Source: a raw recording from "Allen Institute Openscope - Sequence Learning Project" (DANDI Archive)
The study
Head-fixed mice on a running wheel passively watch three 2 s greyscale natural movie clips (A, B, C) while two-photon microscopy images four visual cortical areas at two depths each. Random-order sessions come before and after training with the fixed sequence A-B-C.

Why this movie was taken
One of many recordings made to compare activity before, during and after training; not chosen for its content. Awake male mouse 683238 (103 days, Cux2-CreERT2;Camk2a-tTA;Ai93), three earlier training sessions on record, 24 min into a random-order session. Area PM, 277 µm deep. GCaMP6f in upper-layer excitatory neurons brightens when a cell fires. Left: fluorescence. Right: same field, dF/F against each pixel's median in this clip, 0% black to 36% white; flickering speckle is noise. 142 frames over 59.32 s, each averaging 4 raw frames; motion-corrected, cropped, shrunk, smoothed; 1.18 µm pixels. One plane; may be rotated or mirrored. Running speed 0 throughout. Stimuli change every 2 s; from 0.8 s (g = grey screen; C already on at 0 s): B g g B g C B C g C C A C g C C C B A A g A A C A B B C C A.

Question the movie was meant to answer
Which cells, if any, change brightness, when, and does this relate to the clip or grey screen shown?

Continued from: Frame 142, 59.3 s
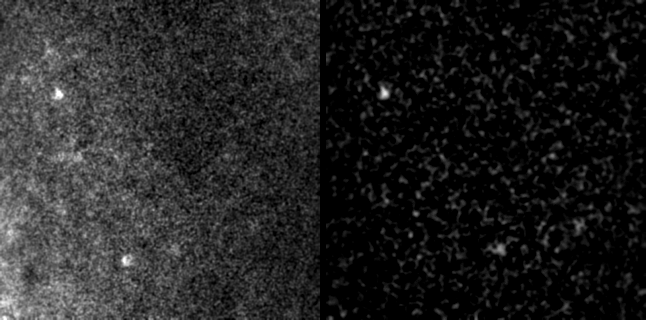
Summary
Upper-layer excitatory neurons in PM fire sparse, brief bursts. Calcium entering with spikes brightens GCaMP6f, and most somata fade within about a second as it clears. Activity passed between small sets of cells throughout, with no burst shared by the whole population. The amount of firing was similar in all conditions, at about 1.3 to 1.8 detected burst onsets per second in A, B, C and grey.

Several cells recurred, recognised by matching position. One soma fired 0.4–0.8 s into the first three Bs (1.3, 7.2, 13.5 s). A second fired later in the first four Bs (2.1, weakly 8.4, 13.5, 35.8 s), with a lagging neighbour in the first three, but also in C (30.3 s). Another fired late in four successive As (38.3, weakly 40.4, 44.2, 46.3 s) and not detectably in B or C. An edge cell fired around three C-to-C switches (21.0, 31.1, 33.2 s). Others ignored the clip: the central neuron burst in C and grey (0, 10.5 s), and one soma that was quiet for the first 44 s then fired in A, B and C (45.0, 51.3, 56.4, 59.3 s).

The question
Yes for when, partly for why. A few cells follow a clip, loosely and unreliably. The best case is the early-B soma: in a recording of the same field two days earlier it brightened 0.4–0.7 s into five of nine Bs and only once in C, and it also did so in a B five days later. The late-A neuron is a weaker case: it missed the first A and the one at 48.8 s, and showed no burst in ten As two days earlier.

Both B cells and the neighbour were silent in the last two Bs (50.8–54.8 s), so presentation of the clip is not sufficient. Strong bursts in grey show that no clip is needed. Few repeats, and picking cells after seeing them, leave the other links as candidates. This agrees with V1, where movie responses are sparse, well-timed episodes that vary in strength (PMC8397750).

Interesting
1. Responses to B vanish in the last 20 s, when burst onsets across the field also fall to about one per second from nearly two. Adaptation, drowsiness or a gaze change could explain it. I am confident of the loss, not its cause. Test: track pupil and eye position and compare B responses within and across states.

2. Small groups fire together in grey (18.5, 27.8 s), and two cells return in separate grey periods (3.8 and 27.8 s; 28.2 and 42.1 s, with a weak event at 9.7 s), each about 1 s or more after grey begins. They could be internally driven ensembles or delayed offset responses. Confidence in a grey preference is low. Test: correlate cells over long grey periods against shuffled timing.

3. The dF/F haze is mostly stray screen light. It adds nearly the same signal to dim and bright tissue, rises at every B, dips through A, and repeats with the same clip timing in two other recordings of this field. A small neuropil part may remain. Test: record with the laser off while the clips play.

4. One soma stays bright with almost no dF/F rise. High resting calcium, strong expression, poor health or steady firing could explain it. Test: check for nuclear GCaMP filling and record its spikes.

